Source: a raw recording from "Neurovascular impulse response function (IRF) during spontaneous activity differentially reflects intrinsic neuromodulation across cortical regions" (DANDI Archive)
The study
The authors use widefield imaging of dorsal cortex in awake, head-fixed mice to ask whether the coupling between spontaneous neuronal activity and blood changes depends on neuromodulators. Pupil, whisking and body movement track arousal.

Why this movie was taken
It is one of many resting-state recordings, with no stimulus, and was not chosen for what it shows. The mouse is a female Thy1-jRGECO1a with EEG electrodes and windows over both hemispheres, anterior up (may be rotated or mirrored). Left: neuronal calcium (jRGECO1a, -6.5 to +9.0% dF/F). Middle: norepinephrine (GRAB-NE, -3 to +3%). Right: total haemoglobin, or blood volume (-2 to +2 µM). Each shows change from the pixel's clip median; brighter is more. Black is outside exposed cortex. The clip runs 0-54 s, 181 frames about 0.3 s apart; in the middle and right panels every second frame is interpolated. Single cells are not resolved; images are smoothed, without motion or bleaching correction by the clip makers. Fluorescence was corrected for haemoglobin absorption, but vessel artefacts can remain. Pupil is 27% of eye diameter at first, then 21-26% (recording median 28). Scale not recorded.

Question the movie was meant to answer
How do calcium, norepinephrine and blood volume vary over the cortex at rest, and how do they relate to each other and to arousal?

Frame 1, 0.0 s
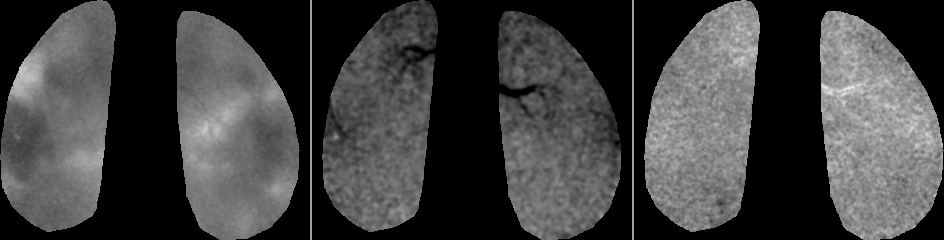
This is the dorsal cortex of an awake mouse at rest, where excitatory neurons, noradrenergic axons and blood vessels share the same tissue. jRGECO1a reports pooled calcium, mostly from Thy1-expressing pyramidal neurons and their processes. GRAB-NE reports extracellular norepinephrine, which is released by axons of locus coeruleus neurons in the brainstem. Total haemoglobin follows blood volume. From other work, local activity dilates arterioles and blood volume rises about a second or more later, while norepinephrine, which rises with arousal, can constrict vessels. The recording asks how these influences combine without a stimulus.

At this moment the cortex is active in patches rather than as a whole. Calcium is raised in an anterolateral patch of one hemisphere and an oblique central band of the other, while lateral cortex, possibly barrel cortex, is low in both. GRAB-NE is fairly uniform and about 1% below its median, a clear low, and the pupil is near its usual size, so neither suggests strong arousal. Blood volume is slightly above median and does not copy the calcium patches, as expected if it reflects earlier activity. One medial branching vessel carries extra haemoglobin; its dark counterpart in the GRAB-NE signal is probably residual absorption, not local norepinephrine loss.

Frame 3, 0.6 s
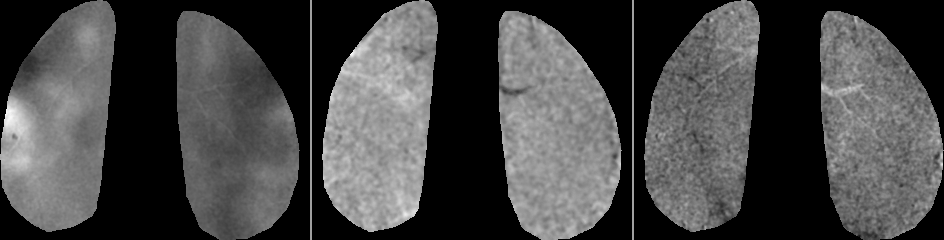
Pyramidal-neuron activity has shifted along the lateral cortex of one hemisphere: the anterolateral patch goes quiet while lateral and posterolateral cortex, low at the start, becomes the strongest calcium site. A band links the two midway, so activity may have spread posteriorly, although separate regions activating in turn would look similar. If this is barrel cortex, whisker input could contribute. The matching region opposite brightens only faintly and that hemisphere is otherwise quieter, so the burst is largely one-sided.

GRAB-NE, in contrast, rises by about 1.6% almost uniformly in both hemispheres, as expected from widely branching locus coeruleus axons, although the pupil average is too slow to test so brief a change. Blood volume falls across the tissue with no clear local increase at the calcium burst, which is too recent. Constriction by norepinephrine is possible, but the simultaneous opposite change could partly be imperfect haemoglobin correction. The GRAB-NE vessel shadow fades while that vessel's haemoglobin stays high, so residual absorption alone, my earlier explanation, looks insufficient.

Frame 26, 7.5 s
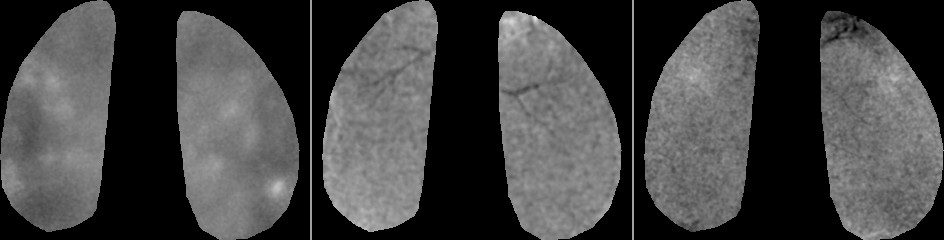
Pyramidal networks along the lateral rim fire in repeated bursts that often engage both hemispheres. Anterolateral cortex was active on both sides at 0.9 s, and lateral cortex, active on one side at 0.6 s, fired strongly in both at 4.2 s while cortex just anterior was low. Paired anterolateral foci followed at 5.7 s beside silent posterior cortex, and by 7.2 s the whole anterolateral to lateral rim fired together in one of the clip's largest bursts. The mirrored timing fits callosal coupling or shared thalamic or whisker input. By 7.5 s only weak patches and one small posterolateral focus remain.

Blood volume is beginning to rise at matching anterolateral spots on both sides. These sites were active from 5.7 s and again at 6.9-7.2 s, so a lag of about 0.5-2 s fits vasodilation, although this blood frame is interpolated. The 4.2 s lateral burst left only a small local increase, so coupling is not simply proportional.

GRAB-NE was raised from 6.3 to 7.2 s, when blood volume was low, and both are now reversing, which fits constriction without proving it. The vessel shadow also appeared in calcium near 2 s, supporting an optical artefact.

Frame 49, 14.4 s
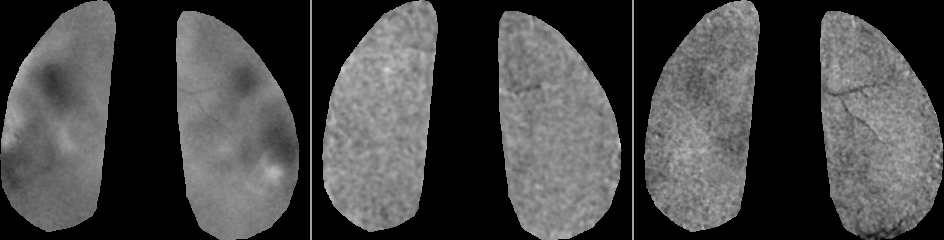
Pyramidal-neuron activity keeps moving between cortical networks. Calcium was raised anterolaterally at 8.7 s, then lateral cortex fell silent while medial cortex rose at 9.9 s. By 10.8 s lateral cortex fired strongly, mainly in one hemisphere. At 12.9 s lateral and anterolateral cortex fired on both sides while central cortex was low; by 13.2-13.5 s activity had passed to paired anterolateral and more posterior patches, and similar anterolateral spots are now below median in each. This mirrored pattern again suggests callosal or shared thalamic input.

GRAB-NE rose broadly by 12.0 s as blood volume fell across both hemispheres, repeating the 6.3 s pairing. The pairing did not hold: GRAB-NE dipped below median at 12.6 s while blood stayed low, rose again at 13.2 s as blood recovered, and was below median at 13.8 s when blood was at its lowest. Both are now near median. Noradrenergic constriction alone does not explain that sequence. The pupil stayed small, so strong arousal is unlikely.

Blood volume is now highest in one hemisphere near its 13.2-13.8 s posterior calcium patch, possibly delayed dilation. The vessel brightened together in GRAB-NE and haemoglobin at 10.8 s, so absorption alone cannot explain it; movement could contribute.

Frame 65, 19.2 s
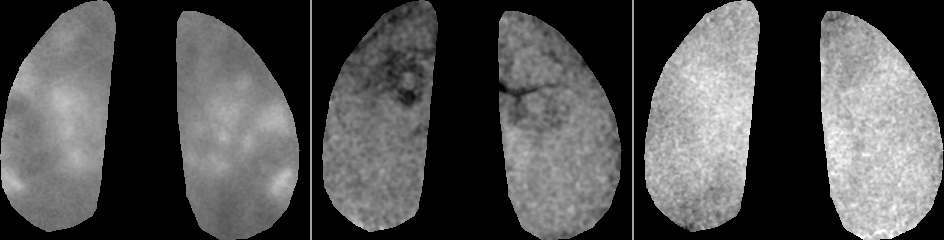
Lateral cortex fired a strong calcium burst in both hemispheres at 15.3 s, larger on one side, and central cortex rose as it subsided at 15.6 s. Anterolateral cortex then burst strongly on both sides at 17.4 s while lateral cortex fell below median. By 18.3-19.2 s small posterolateral foci were paired across the hemispheres, with central patches joining. This bilateral pattern again fits callosal or common thalamic drive.

Blood volume rose broadly by about 0.7 µM at 16.2 s, roughly 0.6-0.9 s after the lateral and central activity, then fell at 17.4 s while GRAB-NE was high. It now rises again across nearly all exposed cortex, having begun anterolaterally at 18.6 s, about 1.2 s after that region's burst. Local dilation may therefore start these rises, but both spread far beyond the active sites. Release from noradrenergic constriction is possible; however, GRAB-NE reached its low at 16.8 s, after the blood peak, so its fall did not clearly lead.

The GRAB-NE fall is deepest around anteromedial vessels, and the branching vessel is now dark there, the reverse of 17.7 s. Residual absorption therefore deserves more weight than my 14.4 s note gave it, and these rapid swings may overstate norepinephrine changes.

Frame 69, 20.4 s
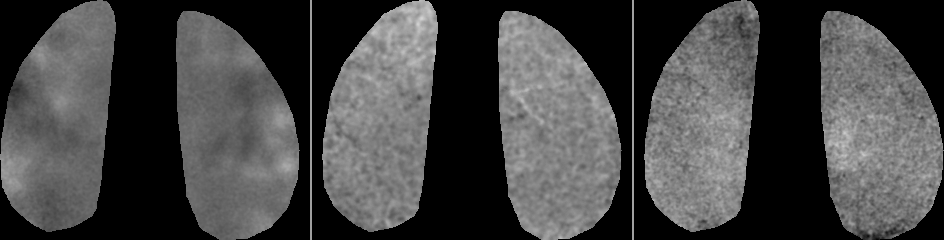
The paired posterolateral pyramidal networks fire again together, with central cortex, at 19.8 s after weakening at 19.5 s. Lateral patches are relatively strong in between. By 20.4 s the foci and most central activity have faded and adjacent lateral cortex is below median, leaving weak patches toward the lateral edges. Whisking and body movement were raised at 18-20 s (0.08 and 5.0, against medians of 0.05 and 1.5), so movement-related input could recruit central cortex as well as callosal or shared thalamic drive. Sampling every 0.3 s could disguise a faster rhythm.

The broad blood-volume rise has collapsed by 19.8 s, the next measured blood frame. That is rapid for arteriolar tone, so release from noradrenergic constriction, suggested at 19.2 s, now looks less likely; heartbeat, breathing or movement may contribute. A medial patch in one hemisphere stays relatively high, possibly local dilation.

GRAB-NE recovers anteromedially and is slightly raised at 20.4 s. The branching vessel was dark there and bright in haemoglobin at 19.8 s; both contrasts then vanish or reverse, favouring residual absorption over a local norepinephrine change.

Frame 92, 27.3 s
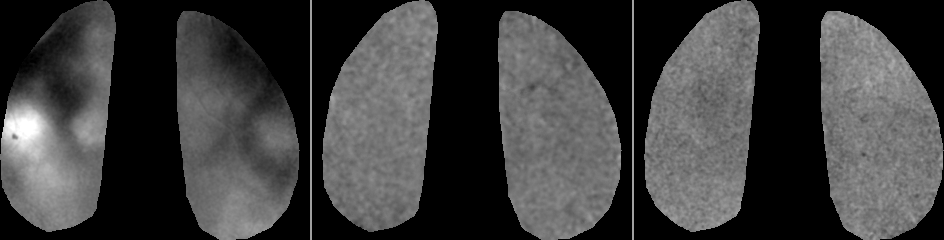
Lateral pyramidal networks alternate burst and silence, and the two hemispheres increasingly fire apart. Lateral cortex burst on both sides at 21.0-21.3 s, was quiet near 22.2-22.8 s, and anterolateral cortex then fired strongly in both at 23.7 s, followed by lateral to posterolateral cortex at 24.0 s. After a broad bilateral rise at 25.5 s, one hemisphere fired a very large lateral burst alone at 26.4 s. By 27.3 s the opposite lateral cortex fires one of the clip's strongest bursts while its counterpart stays near or below median, and anterolateral cortex falls well below median in both. Coupling between the hemispheres is therefore variable. Regional inhibition or lost excitatory drive could explain the silence.

Blood volume rises broadly at 24.6 s, more at the anterolateral sites that fired at 23.7 s, a lag of about 0.9 s that fits local dilation. The 26.4 s burst leaves no clear focal rise; the latest is too recent to judge. GRAB-NE was high and blood low at 21.0-21.6 s, yet both were above median at 24.6 s. Vessels turned dark in GRAB-NE at 22.8 s and bright at 24.0 s as haemoglobin rose and fell. This weakens the constriction I proposed at 7.5 s and favours residual absorption or movement. Interpolation may hide swings.

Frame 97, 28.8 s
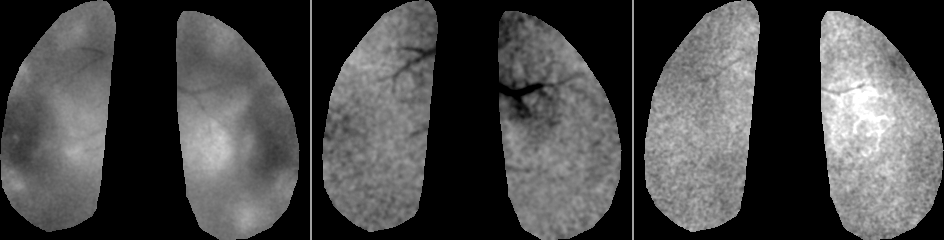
Pyramidal networks in lateral cortex swing between strong firing and near-silence, then settle. The burst on the dominant side subsides at 27.6 s, returns larger at 27.9 s with the opposite lateral site joining, and gives way to deep suppression of anterior and lateral cortex by 28.2 s, most extensive on the dominant side. Such alternation resembles the synchronized up and down states of low arousal, probably paced by cortico-thalamic loops, but the sampling may disguise a faster rhythm. By 28.8 s lateral cortex remains mildly low while central cortex is modestly active.

Blood volume rises in central cortex of the less dominant hemisphere between 28.2 and 28.8 s, along fine branches that may be dilating pial arterioles. The same area had a calcium peak at 27.6 s, so delayed local dilation is plausible. The larger opposite lateral bursts show no matching rise yet.

GRAB-NE darkens sharply along anteromedial vessels but stays near median elsewhere, which favours absorption or vessel movement over reduced norepinephrine release.

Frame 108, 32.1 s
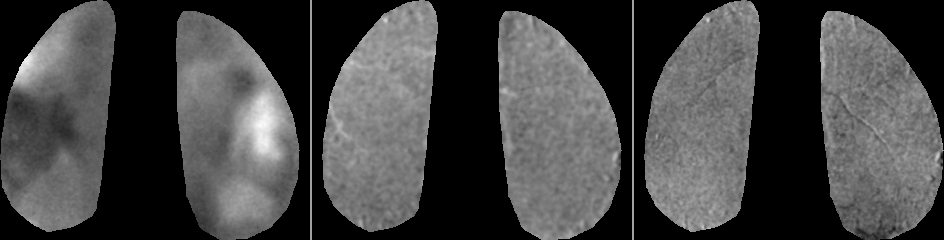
Arterioles in central cortex of the less dominant hemisphere have probably completed a brief local dilation. Blood volume spreads posteriorly along fine, looping branches, peaks near 29.4 s about 1 µM above the surround, stays high at 30.0 s and is back near median by 31.5 s. That course, following the 27.6 s calcium peak and renewed central activity at 28.5-28.8 s, strengthens the case for neurovascular coupling there. The opposite hemisphere brightens only diffusely and shows no focal rise despite its larger lateral bursts, so coupling differs between regions.

GRAB-NE falls across both hemispheres at 29.4 s, then recovers as blood volume declines. The blood rise was already under way at 28.8 s, when GRAB-NE outside the vessels was only slightly low, so a norepinephrine dip is unlikely to have started the dilation. The fall is also deeper over the blood-filled cortex, favouring residual absorption. Paired light and dark vessel edges in the haemoglobin signal at 30.6 and 32.1 s indicate slight movement.

Pyramidal networks burst laterally in one hemisphere at 30.3 s and quieten centrally on both sides at 30.6 s. By 32.1 s the previously weaker side fires a strong lateral burst, while opposite lateral cortex is suppressed and its anterolateral edge active, so callosal or shared drive does not always synchronize the hemispheres.

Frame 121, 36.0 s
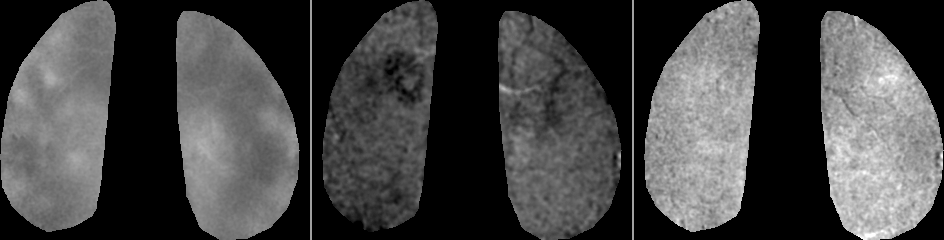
Pyramidal networks swing through alternating bursts and silences in both hemispheres, then settle. The 32.1 s lateral burst has gone by 32.7 s. At 33.3 s lateral cortex is active on both sides while posterior cortex, possibly visual, falls deeply silent, and by 33.9 s the lateral sites fire a strong, nearly mirrored burst with central cortex low. Paired anterolateral patches follow at 34.2 s beside silent lateral and posterolateral cortex, and central and posterior cortex fire on both sides at 35.4-35.7 s. The hemispheres are again coordinated, suggesting shared thalamic or callosal drive.

Blood volume, low at 34.2-34.8 s, then rises broadly. At 35.4 s it is highest at an anterolateral spot in the hemisphere that burst at 32.1 s, matching calcium foci there at 34.2 and 34.8 s, and by 36.0 s it is also raised over the central and posterior sites active at 35.4 s. Lags of about 0.6-1.2 s fit local arteriolar dilation on top of a wider increase.

GRAB-NE rises broadly at 35.4 s, then drops by more than 2% to well below median at 36.0 s. Such a fall is probably too fast for norepinephrine clearance and sensor unbinding alone; in a control mouse, a mutant sensor that cannot report norepinephrine makes steps almost as large. The branching vessel brightened in GRAB-NE with little change in haemoglobin, so residual absorption alone, favoured at 32.1 s, is insufficient; movement probably contributes.

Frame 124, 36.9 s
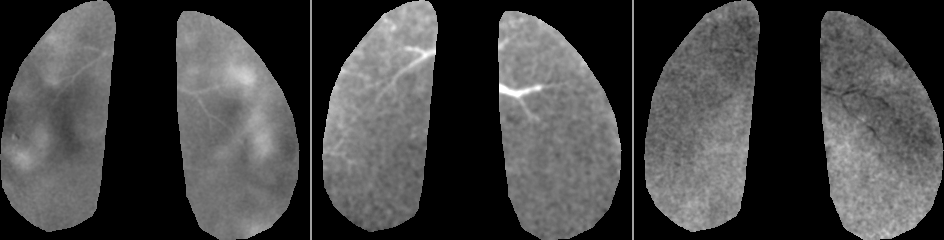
Pyramidal networks in both hemispheres fire a strong anterolateral burst at 36.6 s, after a quiet phase at 36.3 s, while lateral cortex just behind it falls silent. By 36.9 s the burst has subsided and the formerly silent zone is partly active: a lateral band on one side, smaller posterolateral patches on the other. This order suggests activity moving posteriorly, or regions taking turns under common thalamic or callosal drive; lateral inhibition could explain the silent neighbour.

Blood volume falls anteriorly and laterally but stays higher in posteromedial cortex. The burst is too recent for its dilation to appear.

GRAB-NE climbs from below to above median, more anteriorly, where blood falls most. Noradrenergic constriction fits, but the small pupil does not suggest strong arousal. The branching vessels brighten in GRAB-NE and calcium, with one darkening in haemoglobin, so residual absorption, which I discounted as a sole cause at 36.0 s, again contributes. Interpolation leaves the 36.9 s blood and GRAB-NE timing uncertain.

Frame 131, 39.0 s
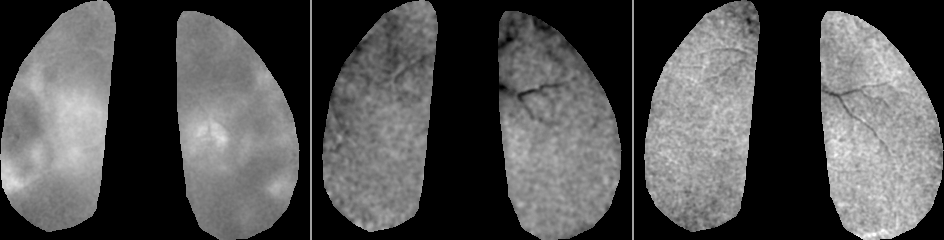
Pyramidal networks fire a lateral burst that shifts posteriorly, then hand activity to central cortex. At 37.2 s one hemisphere's anterolateral edge is active while the opposite lateral cortex is suppressed. Both lateral sites fire at 37.5 s, and by 37.8 s activity is farther back in each, with silent cortex just anterior. This fits posterior movement, although sequential activation by shared thalamic drive remains possible. After a lull near 38.4 s, central cortex activates in both hemispheres by 38.7-39.0 s, with posterolateral foci persisting, as a spell of raised whisking and body movement begins.

Blood volume, lowest at 37.2 s, rises first at paired anterolateral sites by 37.8-38.4 s, about 1.2-1.8 s after their 36.6 s burst, as expected for local dilation. It then rises across both hemispheres by 39.0 s. The lateral burst sites show little focal increase, so a wider vascular influence adds to the local response.

GRAB-NE falls from high to below median, mostly anteriorly, as blood rises. Release from noradrenergic constriction is plausible, but one branching vessel turns from bright to dark in GRAB-NE while its dark haemoglobin contrast fades and returns. Residual absorption alone cannot explain that reversal; movement probably contributes.

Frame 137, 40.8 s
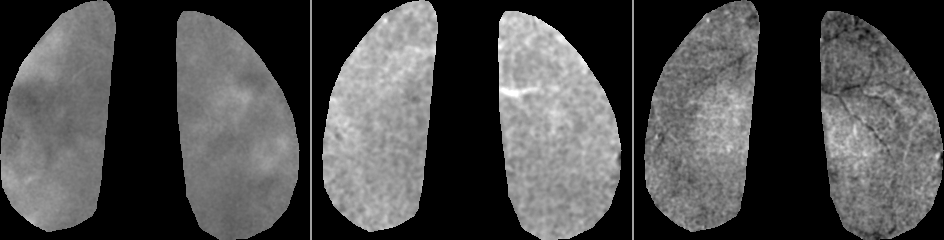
Pyramidal networks in central cortex fire together in both hemispheres, brightest at 39.6 s in one of the clip's most extensive activations, then fall abruptly by 39.9 s. Weaker central patches return at 40.2-40.5 s, leaving mainly faint lateral patches by 40.8 s. Paired posterolateral foci accompany the burst. Whisking and body movement were raised at 38-40 s (0.08 and 4.2, against medians of 0.05 and 1.5), so central cortex, possibly limb and trunk sensorimotor cortex, may be engaged by a small bout of movement, alongside shared thalamic or callosal drive.

Blood volume now shows the clip's clearest bilateral match to calcium. Central patches with fine branches stand out by 39.6 s, persist at 40.2 s and remain raised at 40.8 s as surrounding cortex falls below median. Since central activity began near 38.7 s, a lag of about 1 s fits local arteriolar dilation outlasting the neuronal burst. In other awake mice, fidgeting drives much of the spontaneous blood signal (PMC8802326).

GRAB-NE rises broadly as surrounding blood falls. With movement raised, norepinephrine release and constriction around the dilated centre are plausible, but a general vascular decline or imperfect absorption correction remains possible. A medial GRAB-NE dip on one side overlaps the blood patch, and the branching vessel brightens in GRAB-NE while staying dark in haemoglobin, both favouring residual absorption.

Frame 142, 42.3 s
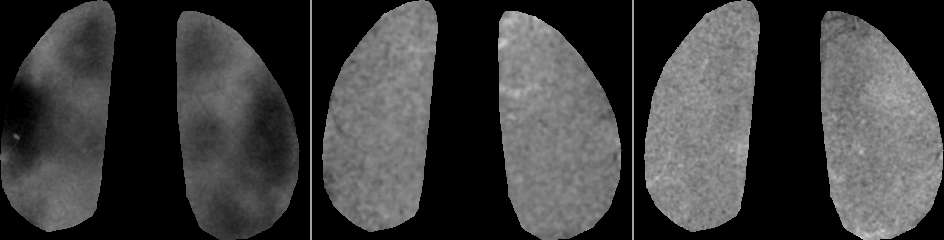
Pyramidal networks in lateral cortex fire together and then fall into deep silence. Foci appear in both hemispheres at 41.1 s. By 41.4 s activity is widespread, strongest laterally on one side, and it largely collapses by 41.7 s. By 42.3 s lateral cortex is far below median on both sides, with paired anteromedial dips. This looks like a synchronized up-to-down transition, perhaps shaped by cortico-thalamic loops and shared or callosal drive. It is not a clear sign of low arousal, because whisking and body movement were raised at 40-42 s and the pupil widened slightly to 26%.

The central dilation has largely ended by 41.4 s, about 2 s after its calcium peak. Blood volume then rises across both hemispheres by 42.0 s. Only a faint anterolateral excess on one side might follow the burst; a wider vascular influence seems to dominate.

GRAB-NE peaks near 1.3% at 41.4 s, which fits norepinephrine release with this small arousal, then falls below median by 42.0 s as blood rises. Release from noradrenergic constriction remains possible. However, so fast a fall is hard to explain by clearance alone, and vessels at 41.4 s were bright in GRAB-NE and dark in haemoglobin, which favours residual absorption.

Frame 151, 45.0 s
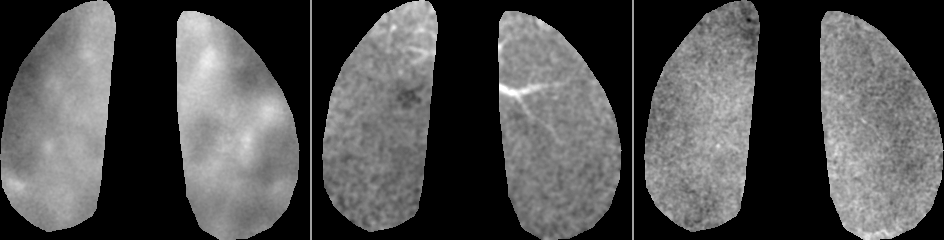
Pyramidal networks rebound from lateral silence into a strong, mirrored lateral burst at 42.6 s, while paired central zones fall deeply silent. Anterolateral cortex fires on both sides at 42.9 s, and by 43.5 s anterolateral and lateral cortex are both deeply suppressed. By 43.8 s central cortex is active on both sides. This exchange between territories again fits shared thalamic or callosal drive, perhaps with inhibition between regions. By 45.0 s calcium has risen broadly, most in one hemisphere, without a strong arousal signature: the pupil is small again.

Blood volume falls by 43.2-43.8 s, with a darker central zone clearest where calcium dipped about 1 s earlier, so reduced activity may have let arterioles constrict. It recovers by 44.4 s, most in central cortex of both hemispheres, plausibly following the 43.8 s activity. The lateral bursts leave no clear lasting focal rise.

GRAB-NE is high while blood is low, then falls, so noradrenergic constriction remains possible. However, its central bright patches at 43.8 s overlie the blood-poor zone, and one turns dark after blood recovers there, favouring residual absorption.

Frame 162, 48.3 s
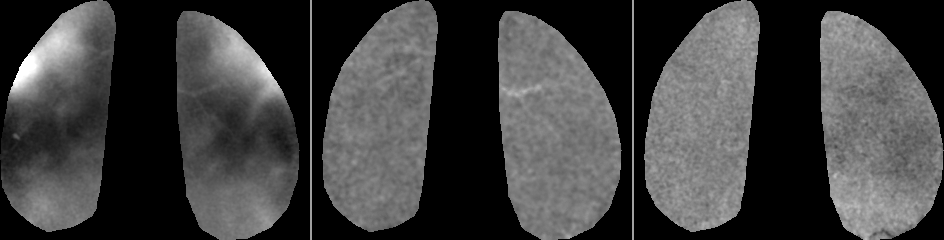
Pyramidal networks alternate between lateral and more medial or anterior territories, often mirrored across the hemispheres. After a quiet phase at 45.6 s, lateral cortex fires alone in one hemisphere at 45.9 s, and the opposite site joins at 46.2 s, a lag long enough to allow callosal recruitment as well as shared drive. By 46.8 s anterior cortex is low on both sides and lateral cortex is deeply suppressed in the hemisphere that fired first, while central cortex is active. Smaller paired lateral foci follow at 47.7 s, and by 48.3 s strong anterolateral bursts adjoin broad lateral and central silence. The order resembles anterior movement, opposite to that at 36.9-39.0 s, so any travel lacks a fixed direction; regions taking turns under thalamic drive could produce the same sequence.

Blood volume falls at 46.8 s, mainly in one hemisphere, and its lateral cortex is again low by 48.0 s despite the earlier burst. Expected local dilation is therefore brief, absent or overridden; the latest burst is too recent to judge.

GRAB-NE rises slightly as blood falls, then stays near median through the anterolateral burst, giving no evidence that a norepinephrine surge drives it. Interpolation may hide brief changes.

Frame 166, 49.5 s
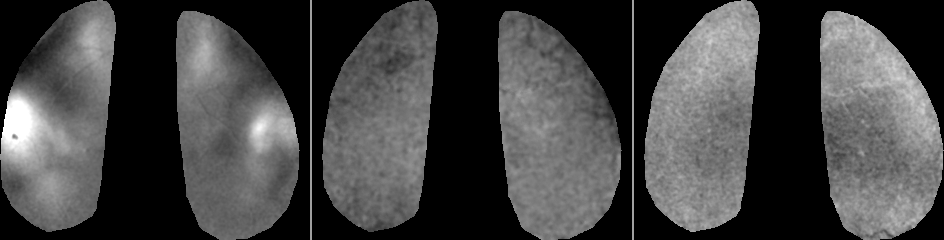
Pyramidal networks in both hemispheres fire a repeated anterolateral burst, then pass activity to cortex farther back. The 48.3 s burst collapses by 48.6 s, and a much larger one fills anterolateral and lateral cortex on both sides at 48.9 s while central cortex is low. It is largely gone by 49.2 s, leaving a small posterolateral focus on one side. By 49.5 s lateral sites fire in both hemispheres, more strongly on that side, with paired anteromedial patches and anterolateral silence. The sequence now runs posteriorly, fitting successive cortico-thalamic up states, though sampling may disguise a faster rhythm.

Blood volume, low centrally at 49.2 s, rises anteriorly and laterally by 49.5 s while central cortex stays lower. This pattern resembles the earlier calcium bursts and suggests local dilation about 1 s after they began, although 49.5 s is interpolated and borrows from the next blood frame.

GRAB-NE falls where blood rises, especially anterolaterally. Eased noradrenergic constriction is possible, but the bright branching vessel in GRAB-NE, dark in haemoglobin at 48.9 s, again favours residual absorption.

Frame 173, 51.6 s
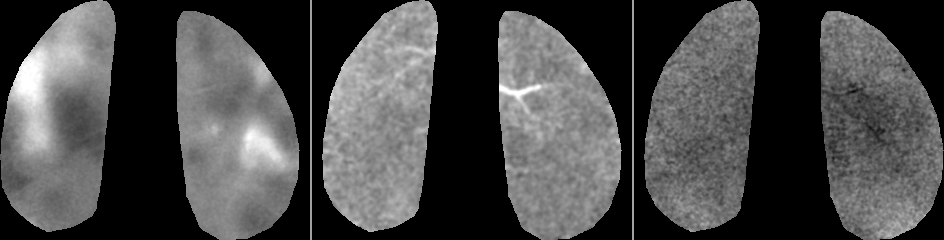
Pyramidal networks pause after the lateral burst, which is gone by 49.8 s, leaving weak patches until 50.4 s. Anterolateral cortex then reactivates in both hemispheres by 51.0 s and fires strongly at 51.3 s, especially on one side, beside deep central to lateral silence. By 51.6 s activity extends posteriorly as a lateral band there and a posterolateral patch opposite. This repeats the 48.9-49.5 s order, fitting successive cortico-thalamic up states, although separate regions could be firing in turn.

Blood volume remains higher anteriorly and laterally at 49.8 s, a measured frame, supporting local dilation after the 48.9 s burst. It evens out, without a clear focus from the 49.5 s burst, then falls broadly by 51.6 s. The newest burst is too recent to judge.

GRAB-NE rises from 50.4 to 51.6 s in step with the blood fall: both have completed about a quarter to a third of their change by 51.0 s. Constriction needs the norepinephrine rise to come first, so the shared timing gives it no particular support. The branching vessel reverses from bright to dark in haemoglobin while brightening in GRAB-NE, so residual absorption probably inflates the rise.

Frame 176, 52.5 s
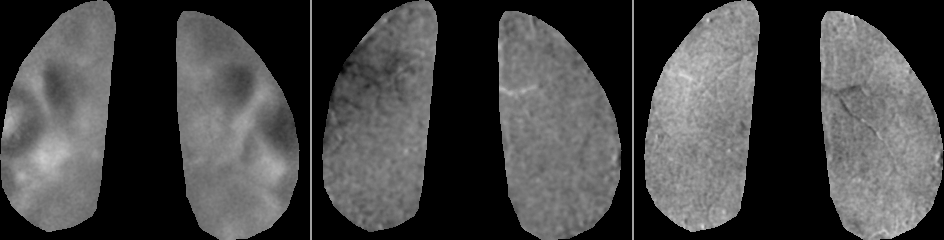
Pyramidal networks complete the posterior handover that began at 51.3 s. The anterolateral burst collapses within 0.3 s, leaving the front of both hemispheres low, while activity persists farther back in lateral cortex, strongest on the dominant side at 52.2 s. By 52.5 s the pattern is nearly mirrored: posterolateral foci are active, and two silent zones are separated by a thin active band. Such symmetry fits shared thalamic or callosal drive with regional inhibition, as cortical territories take turns.

Blood volume recovers broadly by 52.2 s, most over the dominant side's anterolateral cortex, where a short vessel brightens about 0.9 s after that site's strong burst. Local arteriolar dilation on top of a wider rise is plausible; medial cortex opposite stays lower.

GRAB-NE drops in that same anterolateral area, with dark vessel-like lines, while the other hemisphere changes little. Widely branching locus coeruleus axons would rarely produce so local a fall, so residual absorption probably dominates. Paired light and dark edges along the oblique vessel at 52.5 s suggest slight movement.

